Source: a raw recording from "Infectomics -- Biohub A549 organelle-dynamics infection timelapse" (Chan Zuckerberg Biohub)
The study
Live A549 human lung adenocarcinoma cells with fluorescent reporters were filmed over time on Mantis, a combined label-free and light-sheet microscope, in three conditions: uninfected, dengue virus (MOI 5) and Zika virus (MOI 5), 81 fields each.

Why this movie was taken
It is one of many fields of the uninfected control well (no virus or vehicle added), collected for comparison with the infected wells; it was not chosen for any event and may be uneventful. Left panel: fluorescence, green = CAAX-mScarlet (plasma membrane), magenta = H2B-IFP (nucleus). Right panel: label-free phase of the same field, one plane. No channel reports infection. There are 11 frames, 120 min apart, from 5 h to 25 h after the other wells were infected (taking the archive's 'hours post perturbation' as the first frame); no clock is printed. Scale 0.260 µm per pixel in the full-size movie (1196 by 698 pixels). The fluorescence is a projection that may not span the cells' whole depth, shown with gamma 0.7 and fixed contrast; the brightest parts can saturate. Bleaching, drift and focus are not corrected. Fields of one well can overlap, so they are not independent replicates.

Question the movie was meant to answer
How do the membranes, nuclei and label-free appearance of uninfected A549 cells behave over about 20 h, as a baseline for the infected wells?

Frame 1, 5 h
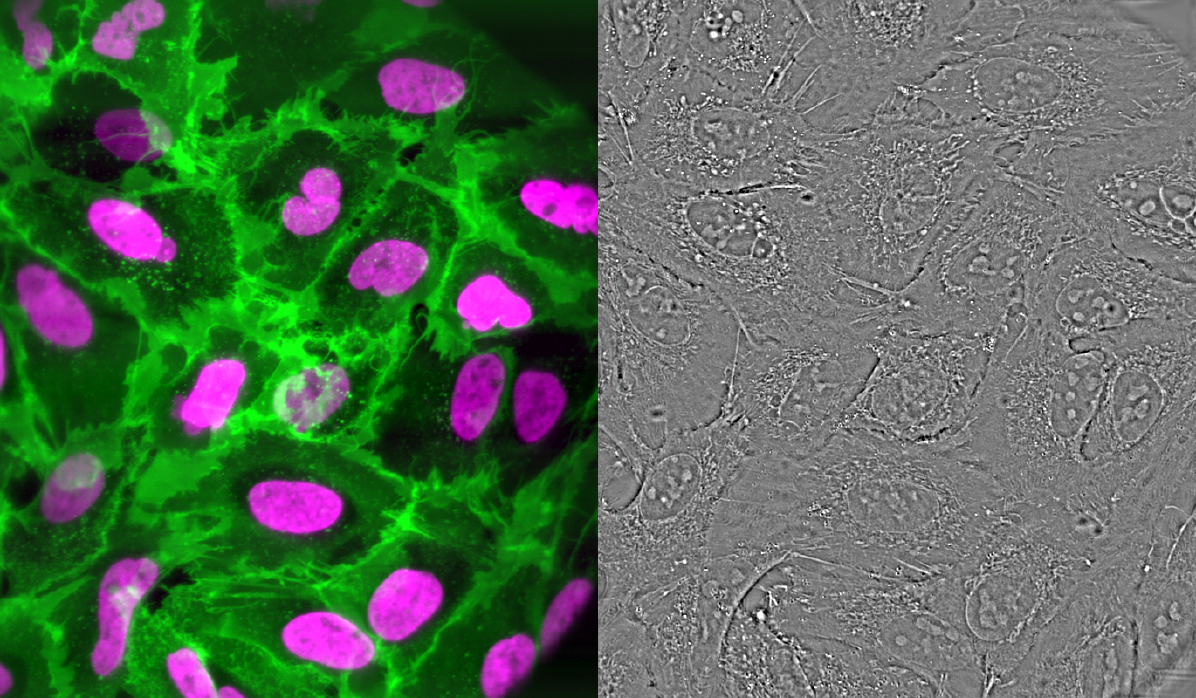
These are A549 cells, an aneuploid lung adenocarcinoma line that grows as a flat, motile epithelial sheet. CAAX-mScarlet is held by its lipid anchor on the inner face of the plasma membrane, and H2B-IFP is built into chromatin, so together they report cell edges, protrusions and nuclear state. Dengue and Zika are known to remodel the ER and eventually kill many host cells; this uninfected well shows how much shape change, division and death occurs without virus.

At 5 h the cells are well spread and nearly confluent. CAAX is strongest where neighbours meet, because spiky protrusions, ruffles and thin lamellae stack membrane there; some membrane also crosses nuclei, probably where one cell laps over another. Scattered CAAX puncta are probably endosomes or small surface structures. Label-free contrast shows several nucleoli in many nuclei, with granules around them that are likely mitochondria, lysosomes and lipid droplets. With no condensed chromosomes or rounded cells evident, the visible cells appear to be in interphase.

Several nuclei are lobed or carry small buds, so irregular nuclei are already part of the uninfected baseline. They could reflect earlier faulty mitoses or nuclear deformation, though some lobed outlines may be overlapping nuclei. H2B brightness varies widely, probably mostly through uneven reporter expression as well as DNA content.

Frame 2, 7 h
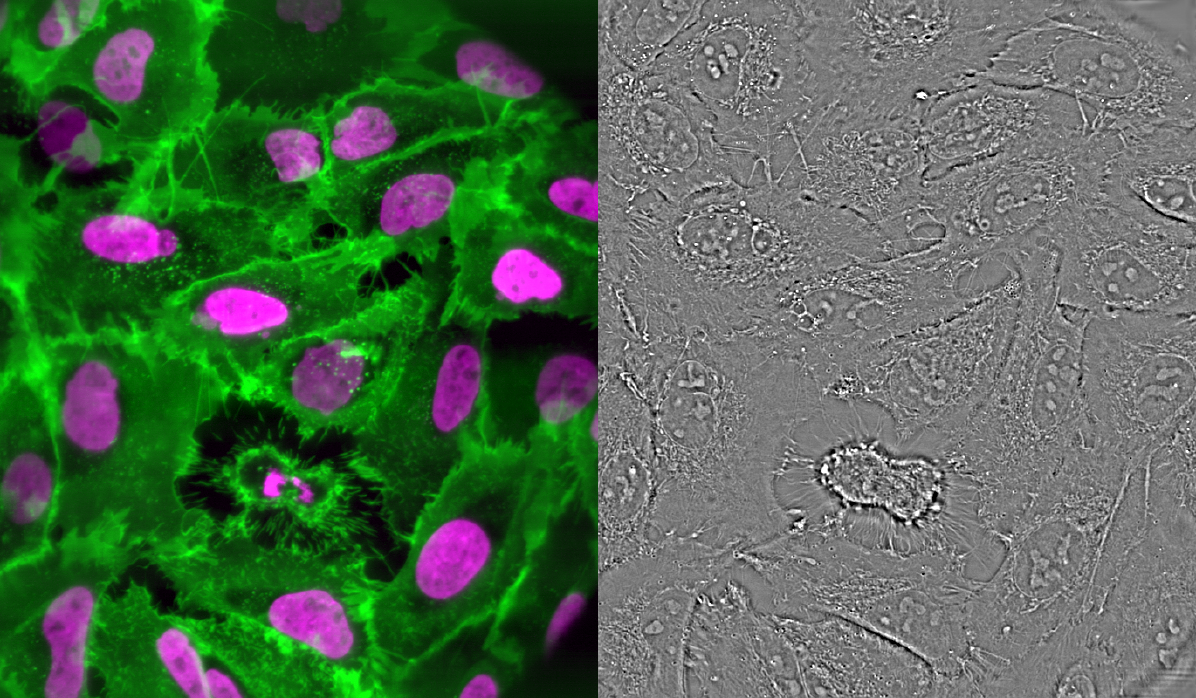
One cell has entered mitosis and is now in anaphase or early cytokinesis, the first clear evidence of cycling in this control field. It is probably the flat interphase cell with the large oval nucleus that lay here at 5 h; mitosis typically takes about an hour, so entry fits between frames. Its H2B is now packed into two compact masses about 8 µm apart, and the label-free outline narrows between them, as expected when an actomyosin ring starts to constrict. A little H2B between the masses may be lagging chromatin, but one frame cannot settle it. The cell body has pulled in, leaving radial CAAX-positive retraction fibres that probably keep it anchored and guide respreading, with bare gaps before its neighbours.

Elsewhere, interphase cells migrate and exchange neighbours. One nucleus keeps its small bud. The double-lobed nucleus above centre has resolved into two nuclei facing each other across a CAAX-positive border. They could have been overlapping neighbours, but each carries a tiny H2B point aimed at the other, which favours recent daughters still joined by, or just freed from, a strand of chromatin.

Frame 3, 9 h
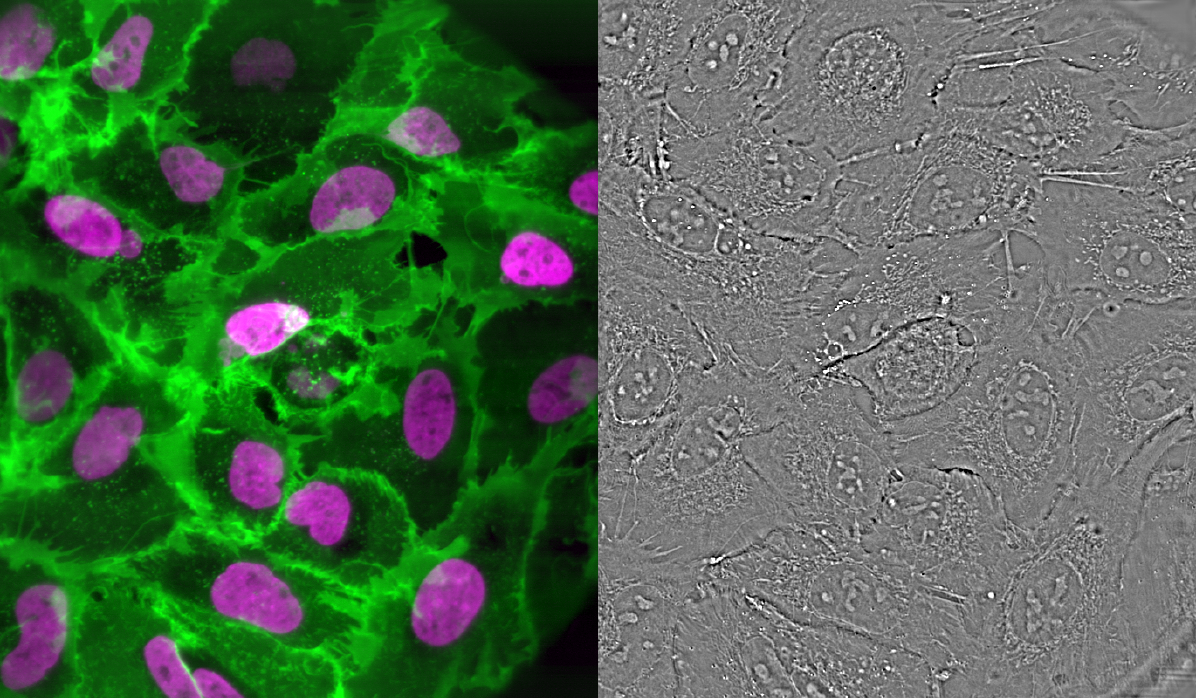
Two nuclei that lay side by side at 7 h have moved about 60 µm apart, each trailing a thin H2B thread toward the other. The threads run roughly in line, brightest at each nucleus and lost in the middle, so these are probably sisters joined by a chromatin bridge that their migration is stretching thin or has broken. In other cells some chromosome bridges survive mitosis and persist into the next interphase (PMC8505897).

The anaphase cell has finished dividing. Its daughters have rebuilt interphase nuclei and flattened back into the sheet; the two nuclei, one notched, are nearly equal in area and H2B brightness, which argues against grossly unequal segregation. Label-free nucleoli have returned, so chromatin has decondensed and ribosomal gene activity has probably resumed. The retraction fibres and bare halo are gone, filled by daughters and neighbours. No separate micronucleus is evident, which weakens but does not exclude the lagging-chromatin reading.

Just above them, the cell with CAAX puncta over its nucleus has pulled in, with a sharp label-free border and granular interior, and its H2B is smaller, dimmer and patchy. It may be thickening, lifting the nucleus partly out of the imaged depth; early mitotic rounding or injury are possible, but neither clear condensation nor fragmentation is visible.

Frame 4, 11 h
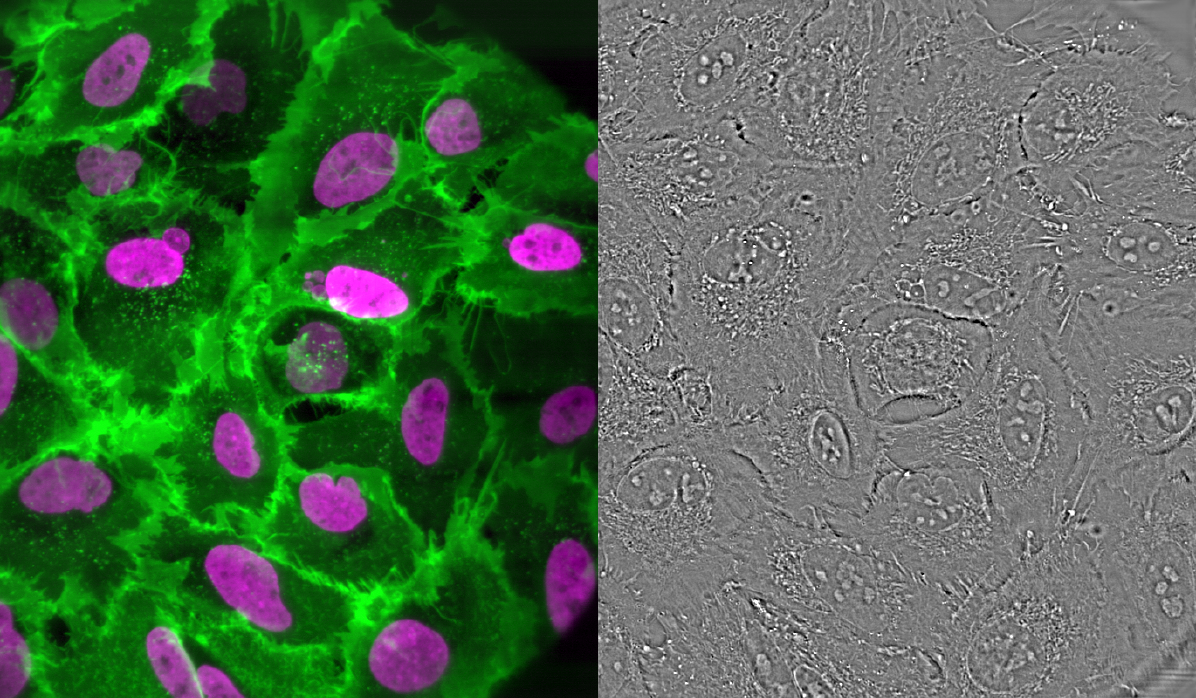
The pulled-in cell has stayed compact but has neither divided nor died over these two hours. Its H2B, small and patchy at 9 h, now fills a larger, rounded interphase-like nucleus with a scalloped edge, as expected if it had been partly out of the imaged depth. The cell is therefore not yet in mitosis, and its nucleus shows no fragmentation. Thin CAAX-positive fibres span a new gap below it, suggesting it pulled away while still tethered. CAAX puncta remain over its nucleus, perhaps endosomes or structures on its upper surface.

The bright neighbouring nucleus shows several small H2B bodies at one end more clearly. They are not new: rounded bodies with their own label-free outlines already abutted it at 7 and 9 h, so migration or rotation has exposed them. They could be micronuclei or nuclear blebs. The long-lived single bud sits at a new angle, consistent with nuclear rotation.

The two daughters of the 7 h division are separating; one nucleus has become narrower while its sister keeps its notch. A faint H2B strand about 20 µm long lies in line with one thread-bearing nucleus, probably a remnant of the bridge. Elsewhere, lamellae have closed the earlier central-right gap.

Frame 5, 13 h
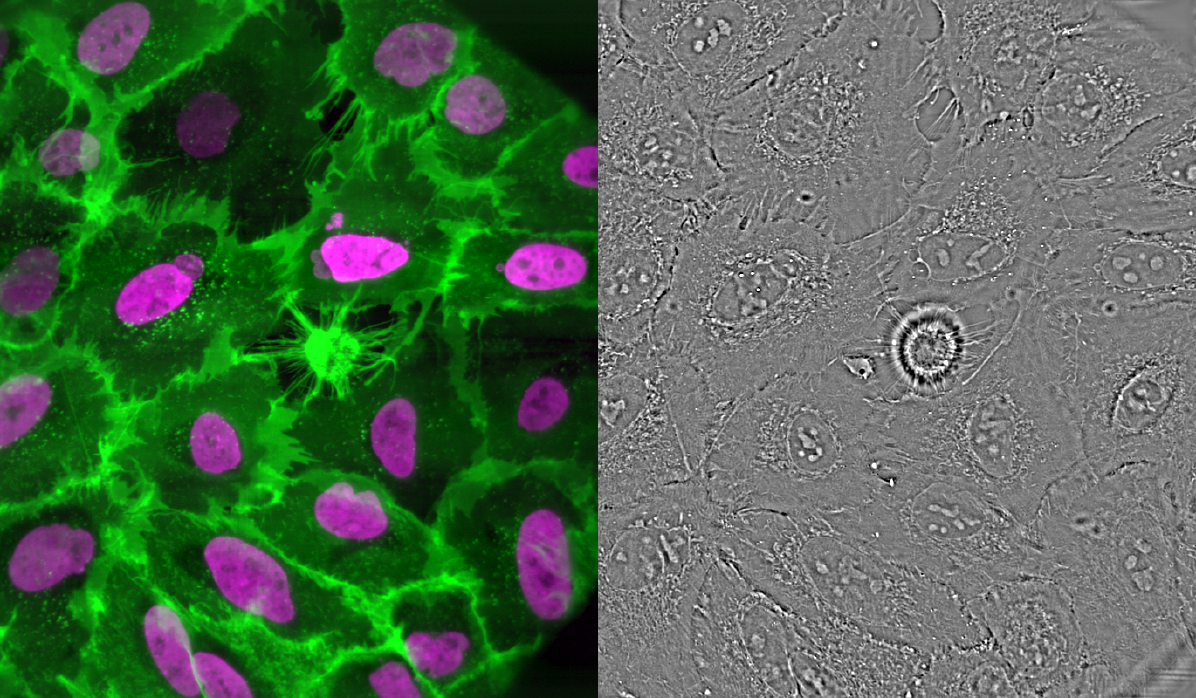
The compact cell has now rounded up, retracting from its neighbours and leaving a dense array of CAAX-positive fibres anchored around a small, bright body. Label-free shows a nearly round, refractile cell, so cortical contraction and loss of spread adhesion have probably made it taller. Mitotic rounding is likely after its interphase nucleus at 11 h, but retraction fibres also occur in dying cells, and no H2B is visible to decide. Its chromatin may lie above the imaged depth, so missing signal does not prove nuclear loss.

Near the lower edge, another cell has probably divided between frames. Two smaller nuclei, one scalloped, occupy the area of one large round nucleus, with a new CAAX-positive border between them and tiny H2B bodies beside them. Those fragments, possibly micronuclei, suggest some chromatin was left behind; an arriving neighbour remains possible.

In the bright neighbouring nucleus, some small H2B bodies now sit clearly apart, supporting micronuclei, while others still abut it. The other nucleus keeps its bud, and one thread-bearing nucleus still ends in a short H2B point. The earlier daughters continue to separate.

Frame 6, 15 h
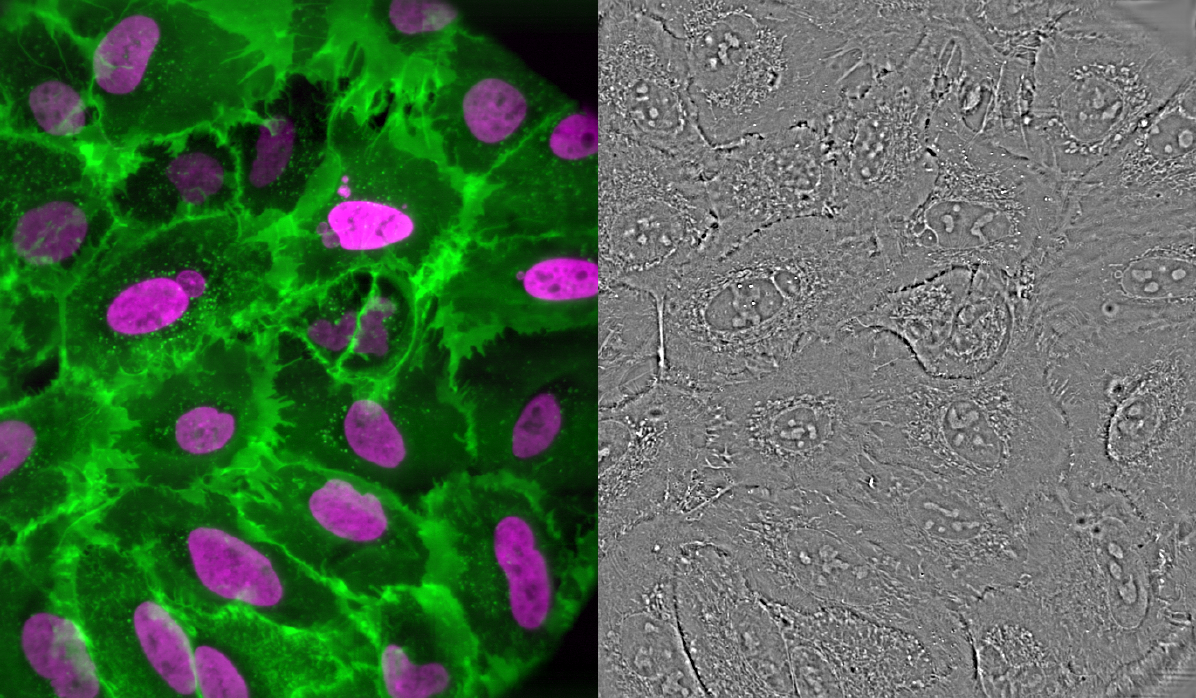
The cell that was rounded at 13 h has most likely completed mitosis: two dim, lobed nuclei now lie either side of a sharp CAAX-positive boundary, inside a compact pair that has respread only partly. Survival as two nucleated cells argues against death at 13 h and suggests the H2B was then out of the imaged depth. The radial fibres are largely gone, and label-free granules fill both cells. The irregular nuclei may still be expanding after envelope reassembly, or may reflect uneven segregation; their later shape should help distinguish these.

A second division was probably missed between frames. Above the budded nucleus, one large, dim nucleus has been replaced by two smaller, equally dim ones of nearly equal size, separated by a new CAAX-positive border. Shared faint H2B fits daughters inheriting low reporter expression, though mitosis itself was not seen.

The bridge remnant persists: from the thread-bearing nucleus a bent H2B strand now runs about 34 µm, well beyond the nucleus, so the chromatin has neither been cut short nor reeled back in. The bud persists, and the bright nucleus keeps its detached, rounded H2B bodies. These cells remain spread, tolerating the abnormalities so far.

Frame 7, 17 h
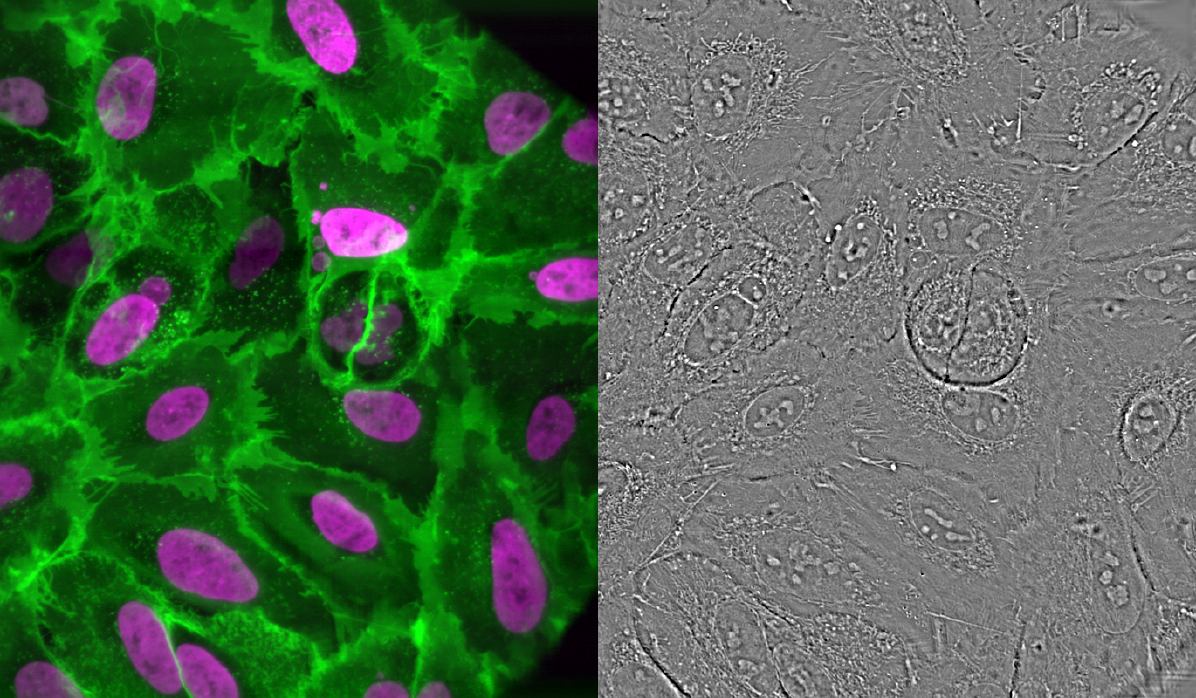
The post-mitotic pair has stopped respreading. Both cells remain packed inside a nearly circular, high-contrast border about 30 µm across, whereas the 7 h division's daughters had flattened within one interval. The CAAX-positive boundary still divides them, and their dim nuclei remain lobed and cover only about two thirds of the area the earlier daughters' nuclei had reached at 9 h. Transient post-mitotic expansion is therefore less likely, and uneven segregation or sustained squeezing more plausible. Crowding or weak adhesion may keep them rounded, but neither cell shows clear death.

The budded cell has also drawn in, gaining a tighter border and a CAAX-positive cluster beside its nucleus, perhaps gathered endosomes. This could be migration or early preparation for division; its chromatin still looks interphase. The two faint-H2B cells have apparently moved apart around it, one partly overlapped by another cell's membrane.

The bright nucleus's H2B bodies are now separately spaced, including those that abutted it, further favouring micronuclei. Both daughters of the 7 h division now have smoothly oval nuclei, their notches gone, so some irregularities are reversible, or hidden by rotation, unlike the persistent bud. The thread-bearing nucleus still trails H2B.

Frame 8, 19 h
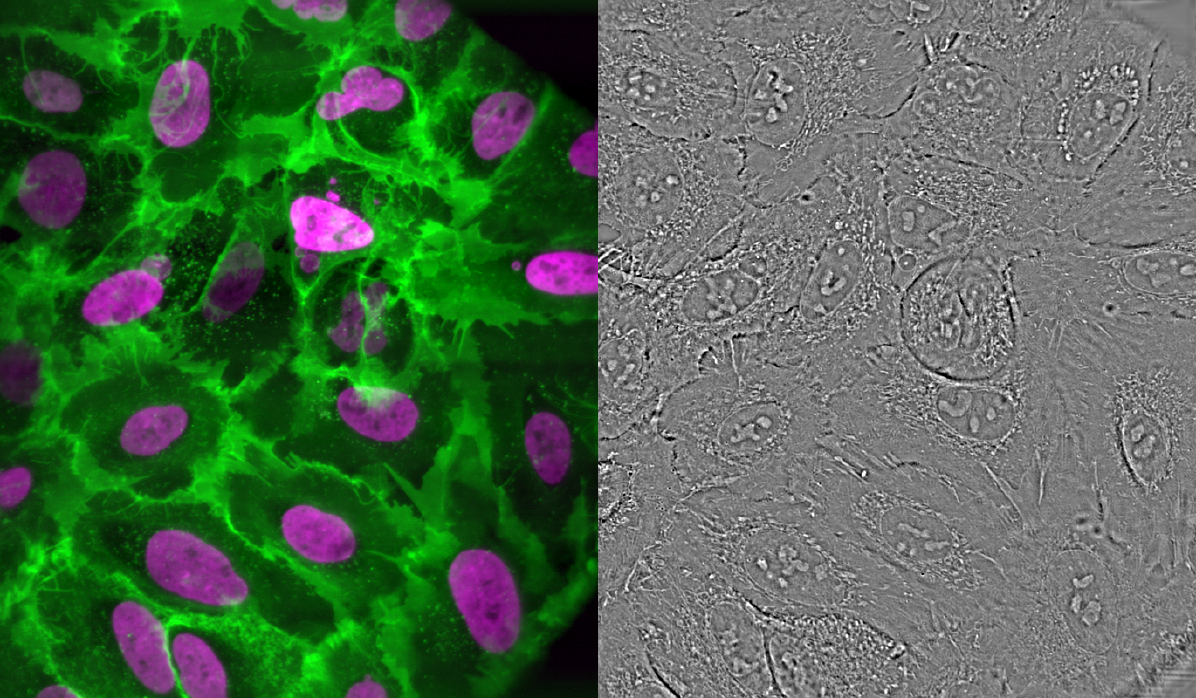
A division was probably missed between frames near the upper edge. The large, bright, smooth nucleus there at 17 h has been replaced by two multilobed nuclei, one at the edge of the field and one about 20 µm below it, close to the bright nucleus, with a CAAX-rich contact between them. Strong lobing of both fits recent envelope reassembly, as in the compact pair, though a faulty segregation or arriving cells cannot be excluded.

The compact post-mitotic pair is still failing to spread, about four hours after its daughters were first seen. The label-free border stays nearly circular, but the CAAX-positive boundary winds between elongated, lobed nuclei. Relaxed tension along this contact, or one cell sliding over the other, could explain that. Neither cell is fragmenting.

The budded cell has lost its tight border, and its CAAX cluster has given way to scattered puncta while its chromatin remains interphase. Its 17 h contraction therefore looks like reversible shape change during migration rather than mitotic entry.

The bright nucleus has become triangular, with small H2B bodies on opposite sides, supporting separate micronuclei. A third nucleus, at the far side of the sheet, now has a small round H2B body standing about 2 µm clear of it; this body had abutted the nucleus earlier, so it too is probably a micronucleus.

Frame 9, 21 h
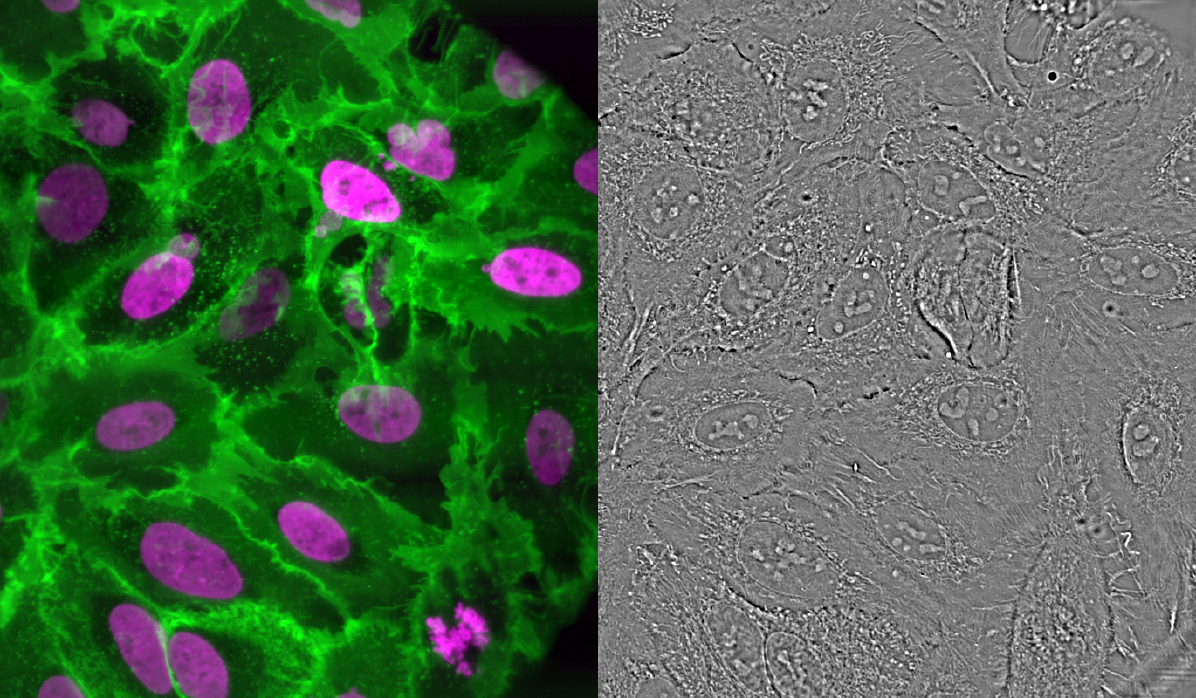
A cell near the lower edge has entered mitosis, probably prometaphase. The large, smooth interphase nucleus there at 19 h is replaced by an irregular cluster of condensed H2B-positive clumps, neither aligned in a plate nor separated into two sets. Label-free nucleoli have gone and granules fill the cell body, as expected when the envelope breaks down and organelles mix into the former nuclear area. The cell is drawing in but is not yet round. Its separate chromosome arms argue against apoptotic condensation.

The compact pair has lost its circular border and become narrower and angular. Its lobed nuclei are squeezed beside folded CAAX membrane and a CAAX-poor oval, perhaps a vacuole or a gap. This could be delayed reshaping or deterioration; flat spreading is still absent.

The bright nucleus is oval again, so its triangular shape was reversible deformation, while small H2B bodies remain on both sides. The multilobed nucleus and the single bud also persist, so neither was transient.

